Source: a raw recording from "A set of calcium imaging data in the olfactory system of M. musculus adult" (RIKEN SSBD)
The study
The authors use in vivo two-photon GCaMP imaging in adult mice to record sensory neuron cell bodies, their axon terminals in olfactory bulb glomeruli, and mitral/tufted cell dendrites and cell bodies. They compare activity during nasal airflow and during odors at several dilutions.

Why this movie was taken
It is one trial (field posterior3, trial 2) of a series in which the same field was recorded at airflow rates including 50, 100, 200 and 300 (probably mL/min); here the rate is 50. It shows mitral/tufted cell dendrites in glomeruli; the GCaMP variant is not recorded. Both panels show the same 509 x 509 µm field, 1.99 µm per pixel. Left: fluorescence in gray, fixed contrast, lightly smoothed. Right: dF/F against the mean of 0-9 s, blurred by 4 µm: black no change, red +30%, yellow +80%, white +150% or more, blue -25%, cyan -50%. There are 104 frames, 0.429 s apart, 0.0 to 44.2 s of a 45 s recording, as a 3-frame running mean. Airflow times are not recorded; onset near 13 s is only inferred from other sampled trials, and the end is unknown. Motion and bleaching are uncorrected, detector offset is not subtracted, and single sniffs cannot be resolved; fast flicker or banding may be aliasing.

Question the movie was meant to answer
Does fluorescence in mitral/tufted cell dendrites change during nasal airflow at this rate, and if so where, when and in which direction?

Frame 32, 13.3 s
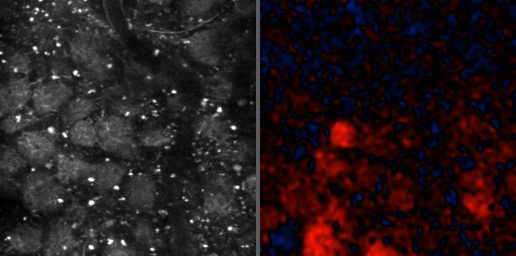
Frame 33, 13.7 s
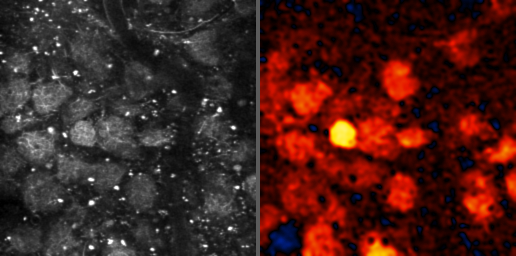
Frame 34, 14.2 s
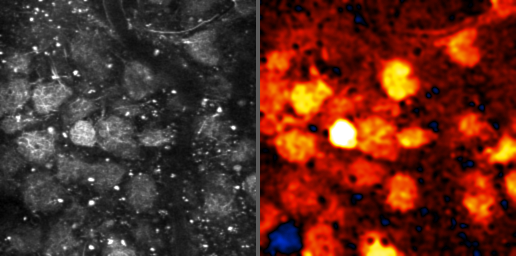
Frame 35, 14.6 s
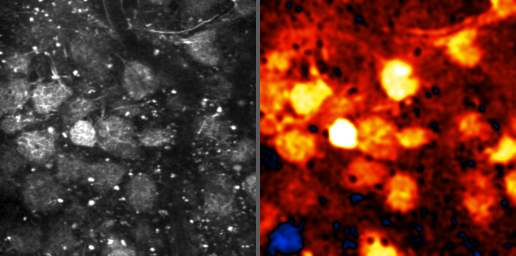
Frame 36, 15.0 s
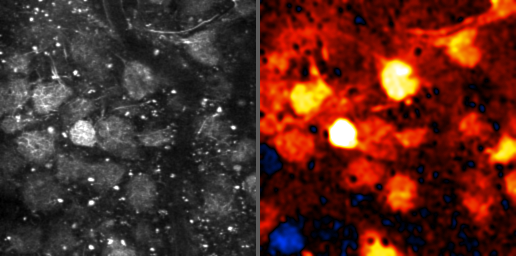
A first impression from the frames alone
Two adjoining tufts have opposite preferences: one responds at airflow onset, the other mainly after the inferred offset. Seen: at 14.2-15.4 s the adjoining tuft holds a clear onset rise. The burst tuft is only faintly raised around 13.3 s and stays weak while nearly everything around it grows. From 23.6-24.5 s this reverses: the burst tuft climbs to about 44-55% with a hot core, and the adjoining tuft follows at about 25-30%. Adjoining dendrites within what looks like one elongated outline therefore differ in response sign and timing, which the notes treat mainly as a late burst. Inference: these are either two glomeruli with different receptor input, or one glomerulus whose sister mitral and tufted dendrites (or tufted-rich and mitral-rich compartments) get different inhibition. The second option would be unusual, because sister dendrites share sensory input.

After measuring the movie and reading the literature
Touching glomeruli prefer airflow start or airflow end
In one spot of a mouse's smell centre, two touching patches of output-cell dendrites divided their responses in all six recordings checked: one rose mostly when air began to flow and more weakly later, the other almost only about ten seconds later, when the air had probably stopped; they are most likely two separate glomeruli.

Two things the claim needs cannot be tested here: whether the two halves are separate glomeruli (no receptor-axon label, no z-stack) and whether the late response follows the end of airflow (no stimulus trace, no varied duration). All movies show one field, so this is one pair of tufts.

What is seen: after registration, the right half rises 52% at airflow onset and 29% late; the left rises 19% at onset and 61% late. In 6 of 6 movies at four flow rates the left half prefers the late period relative to the right, by 0.88-1.34 on the preference index, whereas halves within each of these tufts differ by at most 0.18. Across 11 regions and 6 movies, only 2 of 66 such half-splits exceeded 0.3, both in one weak responder. The left half's late rise stands 17-33 baseline SD above noise in all six. Its onset response is real but small at rate 50 and absent above diffuse background at 100-300. The right half keeps a late response, above 3 SD in 5 of 6. So 'opposite' fits the left half better than the right, and there is no difference in sign.

Two touching glomeruli is the best reading, about 85%. Resting brightness steps at the border, the left half measures 63 um, near the mouse median of 77.5 um, and the onset border is 3-5 um in 5 of 6 movies. Against it, the late signal falls over 15-20 um in all six, broader than the 0-5 um at a known border, and the main movie's onset border is 16 um. Light spread or interleaved dendrites could do this. One divided glomerulus keeps about 8-10%.

The late rise begins at nearly the same time in every trial (half-rise 24.0-24.5 s). At rates 200 and 300 the strongest glomerulus falls steeply at 23.6-24.0 s, consistent with airflow ending near 23 s; at 50 and 100 it decays earlier and gives no mark. The mechanism is untested: the left half dips slightly during presumed flow in 6 of 6 after background subtraction, but each dip is below 3 SD and may be over-subtraction.

Frame averaging blurs times by about 0.4 s and cannot make neighbouring tufts differ; changing the detector pedestal alters sizes, not order.

Onset and offset responses side by side are known in juxtaglomerular neurons (PMC3578271), and some mitral/tufted cells signal decrements. The source paper, probably Iwata et al. 2017, could not be read. What remains new is one airflow-driven example in mitral/tufted tufts.

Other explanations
1. One glomerulus with functional sub-compartments (sister cells, or mitral-rich versus tufted-rich). For: halves touch; late border broad (15-20 um); sister cells can differ (PMC5890244). Against: onset border 3-5 um in 5 of 6, brightness step, uniform halves, combined length, only 2 of 66 control ROI tests showed halves differing, both in a weak responder. About 10%.

2. R's late signal is light or diffuse spread from L. For: broad late border; in 200_1 R late is only z 2.9. Against: R/L is 0.13-0.25 at 24.5-26 s but 0.36-0.59 at 28-31 s in five movies (2.55 in 300_2), and a scaled L trace leaves residuals above baseline SD in 6 of 6. Contributes; as the main cause of R's late part about 15%. It does not remove the L/R difference.

3. L's onset signal is out-of-focus background. True at 100-300 (3 of 3, z 0.6-0.7), partial at 50 (3 of 3 above z 2). It strengthens the contrast.

4. Onset signal belongs to a glomerulus above or below R. Untestable without a z-stack; about 4%; still different glomeruli.

5. Motion, bleaching or display artefact: below 1%. The split survives registration and raw gray values in 6 of 6.

6. Spontaneous late burst: rejected by the same timing in 6 of 6.

7. Delayed response to airflow onset rather than response to its end: about 15%; needs varied duration.

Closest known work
Nearest: PMC3578271 (opened): juxtaglomerular neurons with ON and OFF responses side by side, OFF shown to follow odor end by varying duration. Same: onset and offset responders close together in mouse bulb. Differs: interneurons and odor, single cells, not M/T tufts and airflow. Left as new: one pair of touching M/T tufts divided this way under odorless airflow, without the duration test that paper had.

PMC6397952 (opened, passages): a subset of M/T cells prefer concentration increments or decrements, likened to retinal ON/OFF. Differs: odor steps, single units, no spatial border.

PMC5890244 (opened): sister M/T cells of the M72 glomerulus differ in sign and timing to most ligands. Bears on the one-glomerulus rival. Differs: odor, electrophysiology, no segregated compartments in the passages read.

PMC8059884 (opened, passages): different glomeruli show different time courses to one odorant; glutamate and M/T calcium well correlated. Differs: odor; no offset-only glomerulus in the passages seen.

PMC13116878 (opened): airflow drives glomerulus-specific activity; cites Iwata 2017. No onset/offset pairs seen.

PMC12686850 (opened): glomerular sizes and shapes; no function.

PMC8127944, PMC11908152 (opened): nothing matching in the searched passages.

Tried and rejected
Motion and display artefact: rejected after registration and surround subtraction. Unsubtracted detector offset: pedestals of 0, 5 and 10 change L to 18/63, 20/70, 23/78% and R to 52/28, 60/32, 70/38% (onset/late), so sizes move but order does not. Smooth gradient within one tuft: rejected by half-splits. R late as a pure copy of L: not supported. Response-sign difference: not found. General late bump: only L and one weak area near x11,y161 are late-dominant in the six-movie mean. Uniformly sharp border: not supported for the late signal. Dating airflow end at 50 and 100 from the strong glomerulus: failed. Open copy of source paper: not found. Could averaging or excerpting create it? The 3-frame mean blurs times by about 0.4 s and the smoothing widens borders, but neither can move a response by ten seconds or make two tufts differ; a single optical plane can hide anatomy above or below.

